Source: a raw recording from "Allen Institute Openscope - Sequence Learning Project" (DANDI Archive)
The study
Head-fixed mice passively watch three 2 s natural movie clips (A, B, C; greyscale footage of mice and their surroundings) while two-photon imaging records four visual cortical areas at two depths each. It asks whether cortical neurons come to predict a trained A-B-C sequence, and whether this is common to several areas.

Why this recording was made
It is one of many, from a session with clips and grey screen in random order (3 earlier training sessions on record), 25 min in. Awake male mouse, 103 days old, Cux2-CreERT2;Camk2a-tTA;Ai93; measured running speed is 0 throughout. Area LM, one plane 165 µm deep. GCaMP6f in upper-layer excitatory neurons brightens when a cell fires. Left: fluorescence, fixed contrast. Right: the same field as dF/F against each pixel's median in the clip, black 0% to white +44%; decreases do not show, and flickering speckle is noise. 142 frames over 59.32 s, about 0.42 s apart, each averaging 4 raw frames; motion-corrected, cropped, shrunk and smoothed. Pixels 1.19 µm. Stimuli change every 2 s from 0.8 s (C before that): A, C, grey, C, C, C, B, A, A, grey, A, A, C, A, B, B, C, C, A, grey, B×6 (40.8-52.8 s), A, B, B, B.

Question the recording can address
Does fluorescence in this field change over the minute, where, and with any relation to the stimuli?

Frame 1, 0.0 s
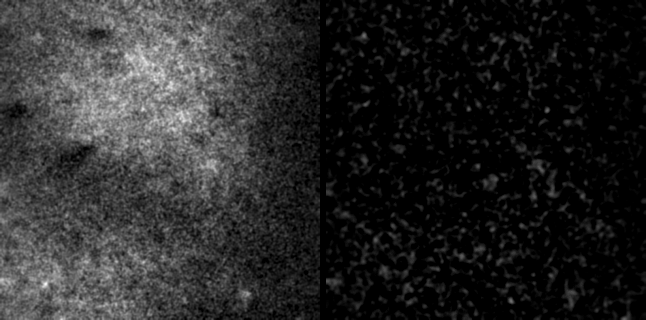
Upper-layer pyramidal neurons of area LM, a higher visual area fed strongly by V1, carry this signal. When such a cell spikes, calcium enters through voltage-gated channels and binds GCaMP6f, which brightens within tens to hundreds of milliseconds and fades over several hundred. Somata should therefore flash individually, while the surrounding mesh of dendrites and axons reports the pooled activity of many cells. Because clips and grey screen arrive in random order, the recording can ask which neurons follow particular images, and whether repeats such as the later run of B weaken responses. It cannot by itself show prediction of A-B-C.

At this moment clip C is on, the mouse is sitting still, and the network looks quiet at this sensitivity. Most fluorescence is a diffuse haze, probably neuropil plus out-of-focus cells, with only a few compact bright spots that could be somata or processes. Dark gaps and the broad dim band are probably blood vessels and their shadows, though uneven expression could contribute. In dF/F, a few faint, roughly cell-sized patches below the middle of the field rise slightly above the speckle. They may be weakly active neurons, but one frame cannot separate them from noise or tie them to the clip.

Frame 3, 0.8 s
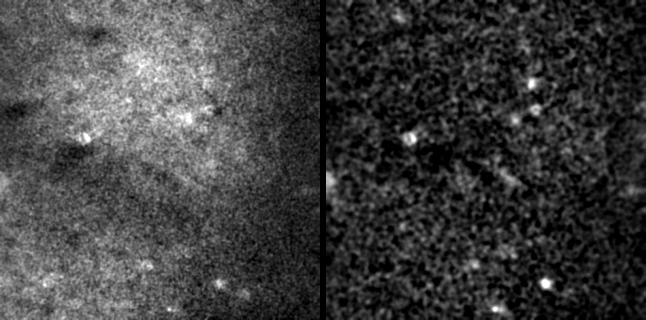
Individual pyramidal neurons begin to fire against the quiet background, and which ones are active turns over within less than half a second. Three compact cells brighten at 0.4 s, while clip C is still on. By 0.8 s two have faded, one is still bright, and a different scattered set has lit up, including a cell beside the dark vessel-like gap. That cell and one other show brighter rims around dimmer centres, as expected for somata because GCaMP6f is largely excluded from the nucleus. The fast fading fits brief spiking followed by the indicator's decay.

The surrounding mesh also rises by about 6% across the field. The rise is larger where the tissue is brighter and fine detail stays in register, so pooled activity in dendrites and axons explains it better than a depth shift; an elongated streak may be a dendrite. Clip A starts at about 0.8 s, so this frame may catch its first response, but the earlier flashes preceded it and a single transition cannot establish a link. The faint patches noted at 0.0 s did not develop into clear transients, so they were probably mostly noise.

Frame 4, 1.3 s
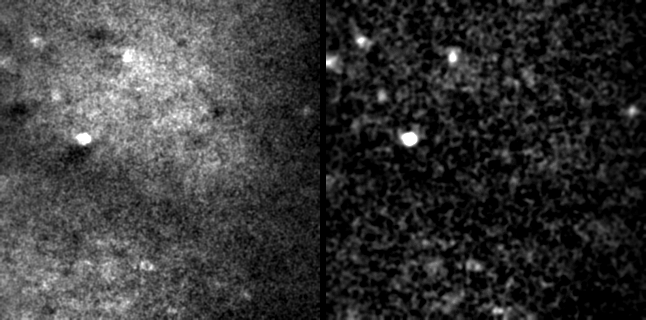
The neuron beside the vessel-like gap has kept firing and probably added a burst of spikes. Its calcium signal climbs from a partial ring at 0.8 s to a solid disc beyond the +44% ceiling, so the apparent loss of its dim centre is probably display saturation rather than calcium indicator entering the nucleus. A single early spike would already be decaying by now.

Around it the active set turns over again. Four other compact sources in the same part of the field and one near the far edge brighten, while the upper cluster and the two brightest lower cells from 0.8 s fade almost completely. A weaker ring-shaped soma in the lower field stays on. The streak suspected to be a dendrite has also faded, in keeping with a brief event.

Clip A has been on for about half a second, long enough for visual drive to reach LM, so some of these cells may be responding to it. The strongest cell was already rising around clip onset, however; whether it fires again when A returns at 14.8 s is a better test.

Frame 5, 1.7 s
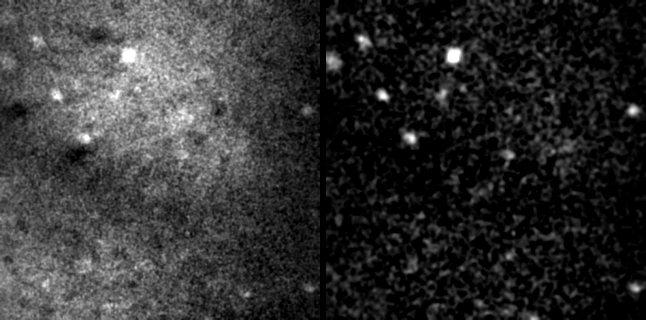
The neurons that joined during clip A are now carrying the activity while the earliest strong responder drops out. The cell beside the vessel-like gap falls from beyond the display ceiling to a smaller, dimmer spot within 0.4 s, so its firing has probably stopped or slowed sharply, leaving GCaMP6f to release calcium as pumps clear it.

Meanwhile the upper cell climbs past the ceiling, and the mid-left and far-edge cells also brighten, which needs further spikes since 1.3 s. The upper-left cell stays bright, the one at the near edge fades, and a new source appears in the far lower corner. The ring-shaped soma in the lower field has gone quiet.

Unlike the earlier rapid turnover, most of the 1.3 s group persists. Staggered rises and falls would suit cells preferring different moments of clip A, now about 0.9 s in, but spontaneous firing could look the same in one presentation.

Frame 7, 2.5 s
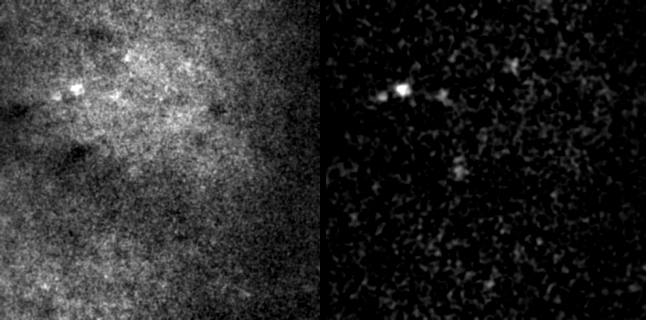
Activity moves on to another small group of neurons and then collapses to almost one cell, all while clip A is still playing. At 2.1 s a central cell that was only faint at 1.7 s passes the display ceiling. A neighbour of the mid-left cell and a cell lower in the same region also light up, while the upper and far-edge cells fade and the vessel-side cell nearly disappears. By 2.5 s the central and mid-left cells are dim, the lower-corner source is almost gone, and only the neighbour remains strong. It probably kept spiking, since neighbouring cells lost most of their signal in the same 0.4 s.

Clip A runs until 2.8 s, so stimulus offset cannot explain the quieting. Adaptation, inhibition or a change in the clip's content could, as could a chance lull. A small depth shift may contribute, but it would not readily explain the one cell that stays bright. The succession still fits cells tuned to different moments of A, but only repeats can test that.

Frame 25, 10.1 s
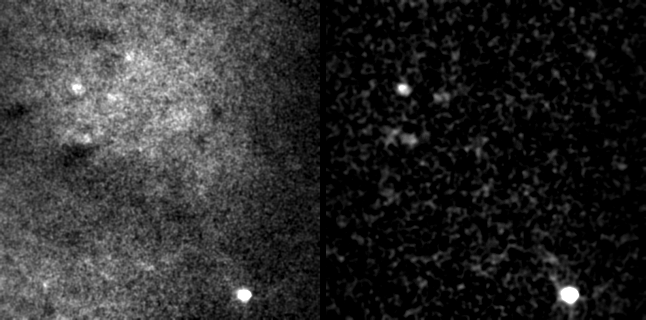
One neuron near the lower edge ends this interval with what is probably a burst of spikes: a faint resting spot saturates by 9.7 s and is largest at 10.1 s, late in the second C of the present run. A thin, weaker process leads away from it, probably a dendrite carrying the same calcium rise.

Before that, the network fell nearly silent at 3.8 s, midway through C, and stayed so just after grey began. A single lower-left cell fired at 6.3-6.7 s, from 1.5 s into grey, so it needed no clip. When C returned, the vessel-side cell and the central cell of the first A were bright at 7.6-8.0 s, about 1 s in, and faded by 8.8 s. Both fired again at 9.7 s, 0.9 s into the next C. The neighbour of the mid-left cell, which had outlasted the others in A, followed at 10.1 s.

C therefore drew the same cells at the same phase twice running, although they were quiet in the C at 2.8 s. Because they also fired in A, with the vessel-side cell first and the neighbour last, they are not A-specific. Broad tuning is possible, and so is a locally organised spontaneous sequence.

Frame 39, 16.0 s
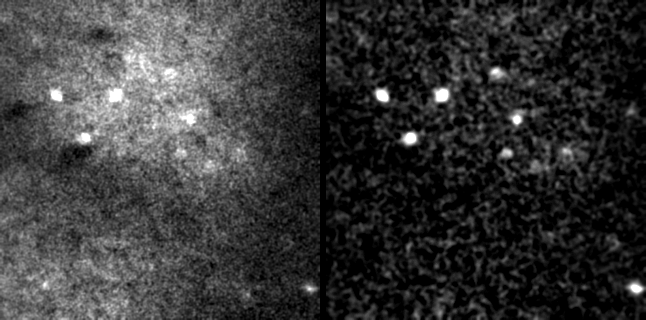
The vessel-side cell keeps firing through the third C and into B, then a scattered group of neurons joins it when A returns. It peaks at 11.8 s, 1.0 s into C, much as in the two preceding Cs, and again at 13.5 s, 0.7 s into B. A lower-left cell flashes at 14.3 s. The lower-edge cell fades after its burst and is almost at rest by 12.2 s. That is 1.4 s into C, close to the clip phase of its earlier burst, so it does not follow C reliably; adaptation or chance could explain this.

The vessel-side cell passes the display ceiling again at 15.1 s, 0.3 s into A, dips, and recovers by 16.0 s. It peaked early in the first A too, but its firing in A, B and C rules out selectivity for A. By 16.0 s the mid-left and central cells of the first A, several weaker sources to their right and the lower-corner source have joined, and the mesh rises by about 4%. The mid-left, central and corner cells were bright at the same phase of the first A, 1.3 s in then and 1.2 s now.

This recurrence favours visual drive, but two presentations cannot exclude spontaneous co-activity.

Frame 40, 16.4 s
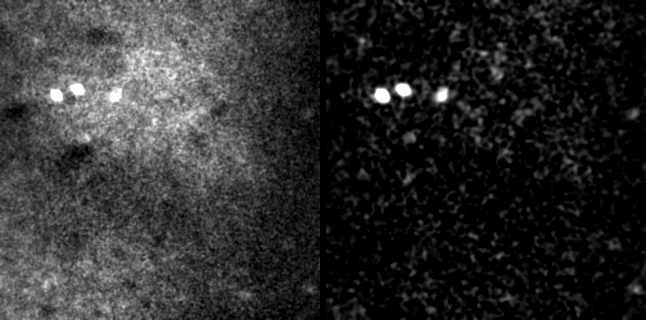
Most of the group active in A stops firing together, while one more neuron fires strongly. The vessel-side cell falls from beyond the display ceiling to a faint patch in 0.4 s. The weaker sources right of centre nearly vanish and the lower-corner source fades, quick loss that fits GCaMP6f decay once spiking ends. The mid-left cell stays saturated and grows, so it probably keeps spiking, and the central cell dims. Between them a neuron absent at 16.0 s is now past the ceiling, most likely from a fresh burst. A depth shift would not easily produce such opposite changes in close neighbours.

The order is informative. The newly active neuron sits exactly where the mid-left cell's neighbour stayed strong at 1.7 s into the first A, and it is again the last of the group to fire, now at 1.6 s. The same central-then-neighbour succession also appeared in C at 9.7-10.1 s. This favours a repeatable succession over chance, though A is not its only trigger, so clip timing and local connections could both contribute. The next A, starting at 16.8 s, offers an immediate test.

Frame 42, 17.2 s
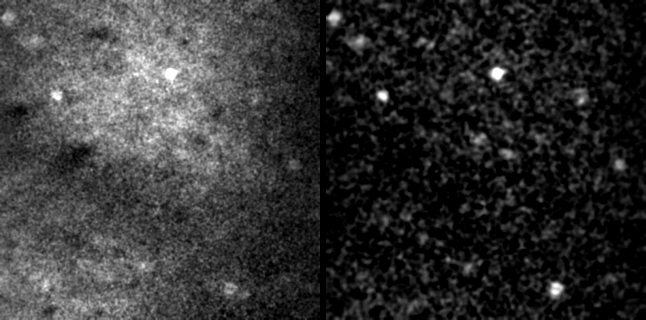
The earlier group finishes decaying, then a different scattered set of neurons fires as A repeats. By 16.8 s the central cell is almost gone and the neighbour of the mid-left cell is dim, while the mid-left cell shrinks from saturation and is smaller again at 17.2 s. Its fade probably looks slower because its calcium had climbed far above the display ceiling, so it need not still be spiking.

By 17.2 s, 0.4 s into A, an upper central cell passes the ceiling, a ring-like soma in the lower field brightens, and weaker sources appear in the upper-left corner and near the far edge. Their abrupt joint rise suits a response to clip onset. The upper central cell is less clear: it was already bright at 16.0 s, still faintly lit at 16.8 s, and had brightened at 2.9 s, just after the first A ended. The closing part of A, rather than its new onset, could be what drives it.

The vessel-side cell stays dark at a phase when it was bright in both earlier presentations. Adaptation could explain that, but it has fired in C and B too, so variable or spontaneous firing is as likely.

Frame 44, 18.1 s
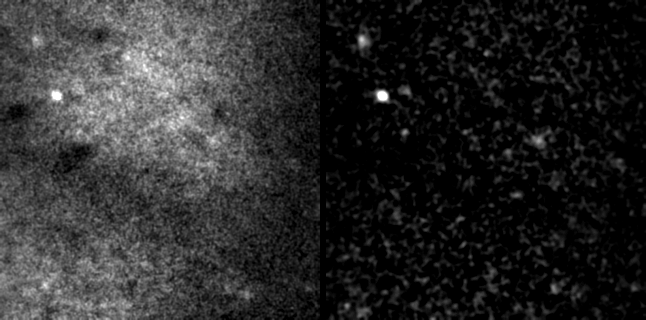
The onset group of A falls away while one neuron fires again. The upper central cell drops from beyond the ceiling to a trace within 0.4 s, which suggests a brief burst followed by calcium clearance. The lower-field soma fades more gradually, and the far-edge source also dims. The corner source at the upper left holds at 17.7 s and is gone by 18.1 s.

The mid-left cell, which had been shrinking, swells at 17.7 s and remains saturated at 18.1 s. Decay alone cannot do this, so it must have spiked again. It has now been bright 1.2-1.3 s into all three As, and outside A it has been no more than faintly active, so it is a better candidate for A drive than the vessel-side cell. A cell right of centre brightens briefly at 17.7 s, and an elongated source above the mid-left cell strengthens modestly by 18.1 s.

At 1.3 s into this A, the field is already sparser than at 1.2 s into the previous one. Repetition-related adaptation could thin the response, but so could trial-to-trial variability.

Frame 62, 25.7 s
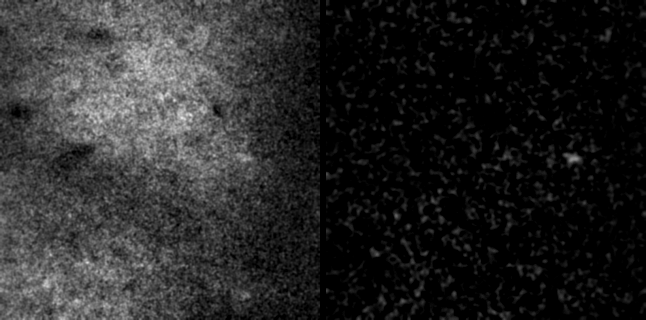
Firing becomes sparse and stays that way, even though A plays twice more. The mid-left cell is back near baseline by 19.4 s, 0.6 s into grey, as its calcium clears. Late in grey, at 20.2 s, thin branching processes light up in the lower-left field and are still visible at 20.6 s, while a short central streak appears only at 20.2 s. The branches are probably dendrites or axons whose cell bodies lie outside this plane, and no clip was driving them.

At 21.5-21.9 s, up to 1.1 s into A, a compact source beside the large vessel-like gap is bright. It lies about 10 µm from the earlier vessel-side cell, so it is a separate structure, and it was faintly active at 1.3 s into the previous A. A central cell joins it at 21.9 s, but the mid-left cell stays near rest, so its firing at this phase is not reliable. The lower-corner source returns weakly at 21.9 s and more clearly at 24.0 s, 1.1-1.2 s into each A. It has done so in all five As, though weakly in some, which makes it the steadiest A response so far.

The upper central cell is bright from 22.7 s, 1.9 s into A, to 23.1 s, so its rise preceded the second A. Near silence follows, and by 25.7 s, 0.9 s into C, only one source right of centre is modestly active.

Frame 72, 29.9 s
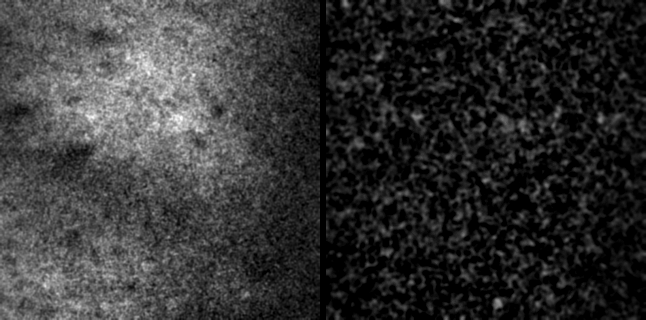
Single neurons fire in succession across C, A and B, with no large ensemble at either sampled clip change. The source right of centre is gone by 26.5 s, when a cell below it brightens; that cell passes the ceiling at 26.9 s and is faint at 27.8 s, as expected of a short burst followed by calcium clearance. Its rise began in late C, before A started at 26.8 s, so A did not trigger it.

About 1 s into A, weak sources appear in the lower-left field and far lower corner. That corner was also active at a similar phase of each of the five earlier As, sometimes weakly. The upper central cell then saturates late in A, at 28.6 s, and fades through B onset, so B did not start its firing. It also lit late in the A at 20.8 s and just after the first A, so late A may favour it.

By 29.9 s, 1.1 s into B, the cells are mostly quiet except for a modest lower-edge source, but the mesh rises by about 3% and dark, soma-sized gaps stand out. The tissue pattern stays in register and brighter tissue rises more, so pooled axonal and dendritic activity around quiet cell bodies fits better than a depth shift.

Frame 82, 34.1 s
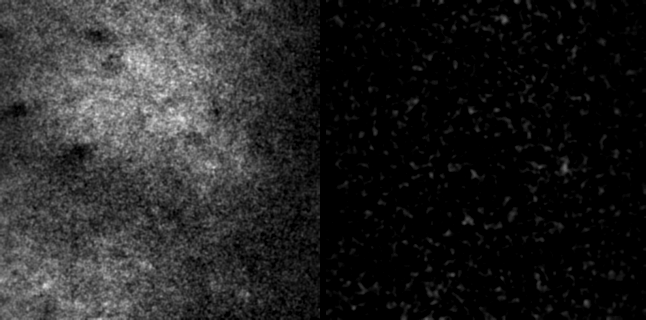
Brief strong firing by single neurons interrupts an otherwise sparse passage through the end of B, its repeat and the start of C. At 30.3 s, 1.5 s into the first B, a lower-field neuron passes the ceiling, with a nearby cell and one in the upper field weaker; it is fading at 30.7 s and lost by 31.1 s, when another to its right is weakly active. At 32.0 s, 1.2 s into the repeat, modest lower-left and upper sources appear. By 32.8 s, around C onset, they have given way to an upper-left and a lower-edge source, both quiet by 33.2 s. At 33.7 s, 0.9 s into C, several scattered cells fire together: one at the upper edge, one in the lower field, one cut by the lower edge, and one right of centre with a short process beside it. Nearly all have faded by 34.1 s, so each probably fired a short burst.

The first B was already sparse, so this repeat says little about adaptation. The mesh rises again at 32.0 s, near the earlier B phase, and at 33.2-33.7 s in C, then falls by 34.1 s. The tissue pattern stays in register, so depth shifts are an unlikely cause. The rise in C is nearly as large in dim tissue as in bright, so stray light from the screen may add to any pooled activity.

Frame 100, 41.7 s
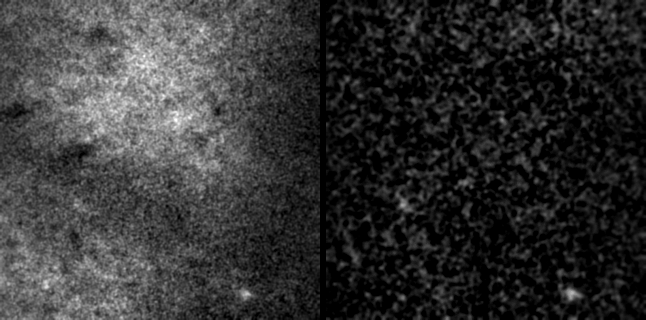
Strong firing returns in A and carries on into grey, passing among individual neurons. The vessel-side cell fires at 35.8 s, 1.0 s into C, as it did in three earlier Cs. Late in the same C, at 36.6 s, one lower-edge cell fires. By 37.9 s, 1.1 s into A, it has faded, a cell right of centre has passed the display ceiling and the far lower corner source is bright. That corner has now been active about 1 s into all seven As, and in no B, C or grey, so it is probably visually driven by a moment in A, with variable strength.

The upper central cell saturates at 38.7 s, 1.9 s into A, and is still bright at 39.1 s, 0.3 s into grey. There a second lower-edge cell and a thin lower-left process, probably a dendrite or axon, join it. Both were dark at 38.7 s, so they began close to the change to grey and are not left over from A. The lower-edge cell is still saturated at 40.4 s, so it probably kept spiking under grey. It sits where the 10.1 s burster did, so C is not required. The process overlaps a branch lit late in the earlier grey.

By 41.7 s, 0.9 s into B, that cell is still fading and the mesh is raised by about 3%, with no clear ensemble response to B.

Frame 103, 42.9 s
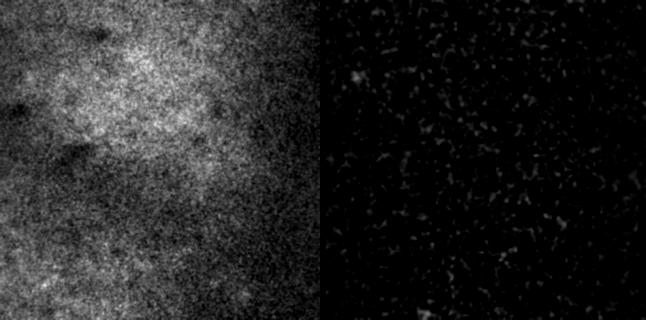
Neurons fire in brief succession late in the first B, then the network goes very quiet as the second B begins at 42.8 s. At 42.1 s a soma-sized source at the left edge of the lower field brightens strongly. By 42.5 s it has faded, while a mesh-like patch about 60 µm across appears just beside and below it. That is too wide for one cell body, and it contains thin strands, so it is probably a set of dendrites or axons. A top-edge source flashes at the same time and is gone by 42.9 s. The lower-edge cell reaches baseline about now.

At 42.9 s only weak upper-left and lower-edge sources remain, and the mesh has dimmed by about 4% since 42.1 s without any shift of the tissue pattern. The same two sources, at the same positions, were lit at 32.8 s, just after an earlier B gave way to C. The shared event is therefore the end of B rather than what follows it, and B's final moments may drive them. The left-edge and top-edge sources, in contrast, are not the pair seen at 32.0 s, which lay far from them. The coming repeats can test both timings.

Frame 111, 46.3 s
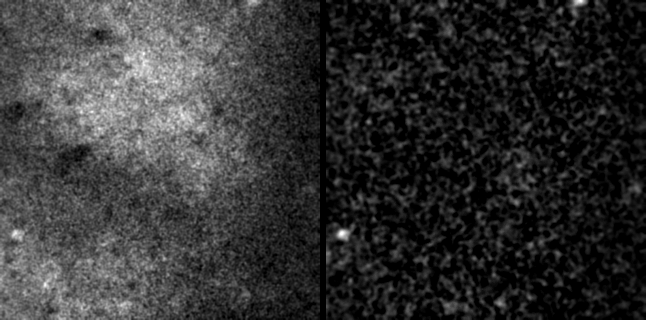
Firing now begins to recur at a consistent phase of B, the best sign so far that B times some of these cells. The left-edge cell of the lower field is strong again at 46.3 s, 1.5 s into the third B; it rose modestly at 1.0-1.4 s into the second and strongly at 1.3 s into the first. The top-edge source joins it, as it did late in the first B, and left only a trace at 44.6 s, late in the second; the lower-left strands were faintly lit then too. The left-edge cell was not active in the three Bs before this run, so its drive by B has appeared only now, which is the opposite of adaptation.

The upper-left activity comes from two neighbours about 11 µm apart. One is bright at 43.8-44.2 s and again at 45.9 s, 1.0-1.4 s into B. The other takes over at 44.6-45.0 s, across the change between clips, as it did at 42.9 s. Different preferred moments of B would explain the handover, and no depth shift is needed. A lower-field cell fires briefly at 43.3 s and a lower-left cell more strongly at 45.4 s, and no broad ensemble forms.

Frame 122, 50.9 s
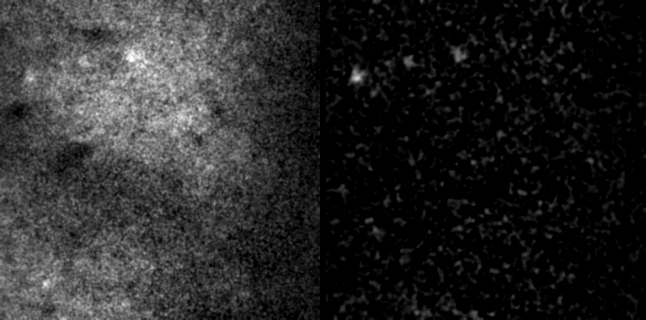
Another neuron joins the B run with a probable strong burst, while the B-timed cells keep their places with variable strength. Near the vessel-like gap, a cell barely above noise at 47.1 s is saturated from 47.5 to 48.4 s, 0.7-1.6 s into the fourth B, then fades to a trace by 48.8 s. It lies about 18 µm from the vessel-side cell of the earlier clips, so it is a different neuron. It does not fire in the next B, so B alone does not ensure its response.

The left-edge cell is weak at 48.0 s, 1.2 s into the fourth B, and returns strongly at 50.1 s, 1.3 s into the fifth. Over the five Bs it has been strong and weak in turn, which could be chance. The top-edge source does not join it at 50.1 s, but the lower-left strands light faintly at 48.4 and 50.5 s, 1.6-1.7 s into each B.

The two upper-left neighbours stay apart in time. One is bright at 48.0 and 49.6-50.1 s, about 1 s into B, the other just after both B transitions, at 48.8 and 50.9 s, which supports different preferred moments. Two upper cells join modestly at 50.9 s, probably too soon after onset for the new B to have driven them.

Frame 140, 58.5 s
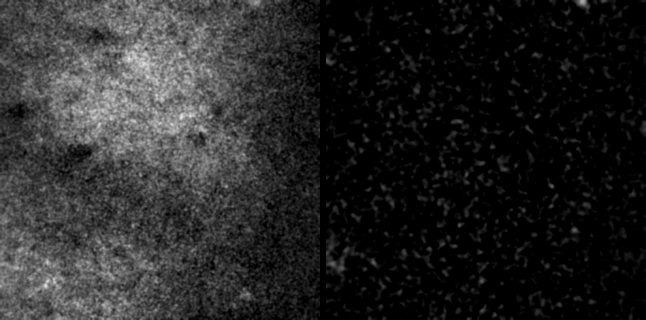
Several neurons now return at their own phase of B every time it plays, and others return with A, so clip-timed drive is more likely than spontaneous firing. The left-edge cell is modest at 52.2 s, 1.4 s into the sixth B, silent through A, saturated at 56.0-56.4 s in the next B and bright again at 58.1 s. The upper-left neighbour that prefers mid-B fires at 52.2, 56.0 and 57.6-58.1 s. Its partner, the end-of-B cell, is bright at 53.0 s, just after B gave way to A, so the end of B and not the start of another B seems to drive it.

In the A between, at 53.9 s, the cell right of centre passes the ceiling and the far lower corner source brightens, 1.1 s in, as both did at this phase of the previous A. The corner source has now responded in all eight As.

The left-edge cell's strong response after A would fit release from adaptation, but its earlier B responses were just as uneven. A further lower-left cell joins at 56.0 s. At 58.5 s, 1.7 s into B, the top-edge source and the lower-left strands light together, as at 42.5 s and, for the top-edge source, 52.6 s. These processes probably share a late-B input. Recurrence suggests visual tuning, not prediction of a sequence.

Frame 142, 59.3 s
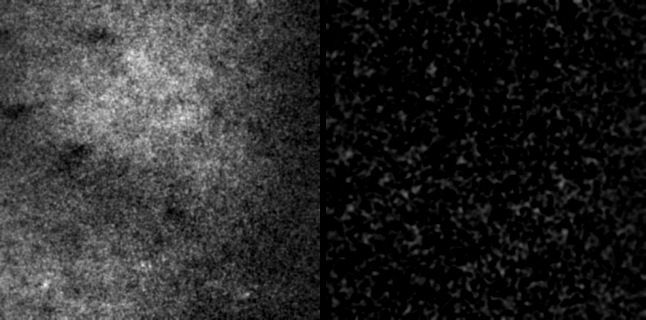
The network ends the minute near silence, after one last brief turnover at the change between two B clips. The top-edge source and lower-left strands fade together within 0.4 s, in keeping with a short shared event. At 58.9 s they are replaced by an upper-left cell and a compact source right of centre, both modest and both lost in the speckle by 59.3 s, so each probably fired only a few spikes. The new B began at about 58.8 s, too late to have driven them easily. The upper-left cell is the neighbour that has fired around the end of most Bs in this run, which suits drive by B's last moments.

By 59.3 s, 0.5 s into B, visual input has had time to reach LM, yet no ensemble forms. The mesh has begun to rise again, by about 2.5% since 58.9 s. It has climbed at this point in the earlier Bs too, while the tissue pattern stays in register, so the rise follows the clip rather than a depth shift. Stray screen light could supply part of it.

Over the minute, sparse firing recurs with the clips in a few cells: the far corner source about 1 s into every A, and the left-edge cell and the mid-B upper-left cell in every full B of the later run.

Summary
In upper-layer LM, spikes let calcium into pyramidal neurons and GCaMP6f reports it as brief flashes. With the mouse still, firing was sparse and passed among small, changing groups, most cells fading within about a second. Several neurons fired in the first A (0.8-2.5 s). Some of them fired again in two Cs (7.6-10.1 s) and in A at 15.1-16.4 s, the vessel-side cell first and a neighbour of the mid-left cell last. A lower-edge cell burst at 9.7-10.9 s in C, probably filling a dendrite with calcium, and again at 39.1-41.2 s from the start of grey. After about 18 s activity thinned to single strong events (26.9, 28.6, 30.3, 37.9, 38.7 s) and one scattered group at 33.7 s in C. From 42 s several cells recurred at fixed phases of B. The field ended nearly silent at 59.3 s. No large ensemble answered any clip consistently.

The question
Yes, in part. Fluorescence changes mostly in scattered single somata, and a few are tied to the clips. A source in the far lower corner rose 0.9-1.3 s into all eight As and at no other time. A left-edge cell (1.0-1.6 s in) and an upper-left cell (about 1 s in) rose in all eight full Bs from 40.8 s, though hardly or not in the three before. The left-edge cell was merely weak at 48.0 s. The vessel-side cell fired about 1 s into four of seven full Cs, but also in two As and one B. The whole field also follows the clips, peaking about 1 s into each well-sampled B and dipping late in A and C. Part of this is nearly even across dim and bright tissue and has the same time course in another mouse's area PM, so stray screen light may add to pooled activity. No depth shift was detectable. Firing in grey shows that clips are not required. In this mouse line under such imaging most single spikes go undetected (PMC8060029), so quiet is not silence. Prediction of A-B-C is untested.

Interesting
1. The B-timed cells respond in every B from 40.8 s, with uneven strength and no steady decline, after little or no response to B at 12.8, 28.8 and 30.8 s. Fluctuating excitability or brain state, rather than adaptation, could gate a timed input. In mouse V1, movie-driven episodes keep their timing while their gain changes across weeks (PMC8397750). Timing: fairly sure; cause: a guess. Many randomised B trials with pupil tracking would test it.

2. Two upper-left neurons about 11 µm apart fire at different moments of B: one about 1 s in (43.8, 45.9, 48.0, 49.6-50.1, 52.2, 56.0, 58.1 s), the other as B ends (32.8, 42.9, 44.6-45.0, 48.8, 50.9, 53.0, 58.9 s), whether B, C or A follows. Neighbours may receive different visual input. Moderate to good confidence. Separate their traces with neuropil correction at full frame rate and map receptive fields.

3. Lower-left strands spanning roughly 60 µm light up 1.6-1.9 s into most Bs, not in A or C, sometimes with a top-edge source (42.5, 58.5 s). This could be a dendrite or axons sharing a late-B input. Moderate confidence in the timing, low in the identity: other processes in this region also lit in grey (20.2, 39.1 s). Volumetric imaging with sparse labelling could identify the parent cell.

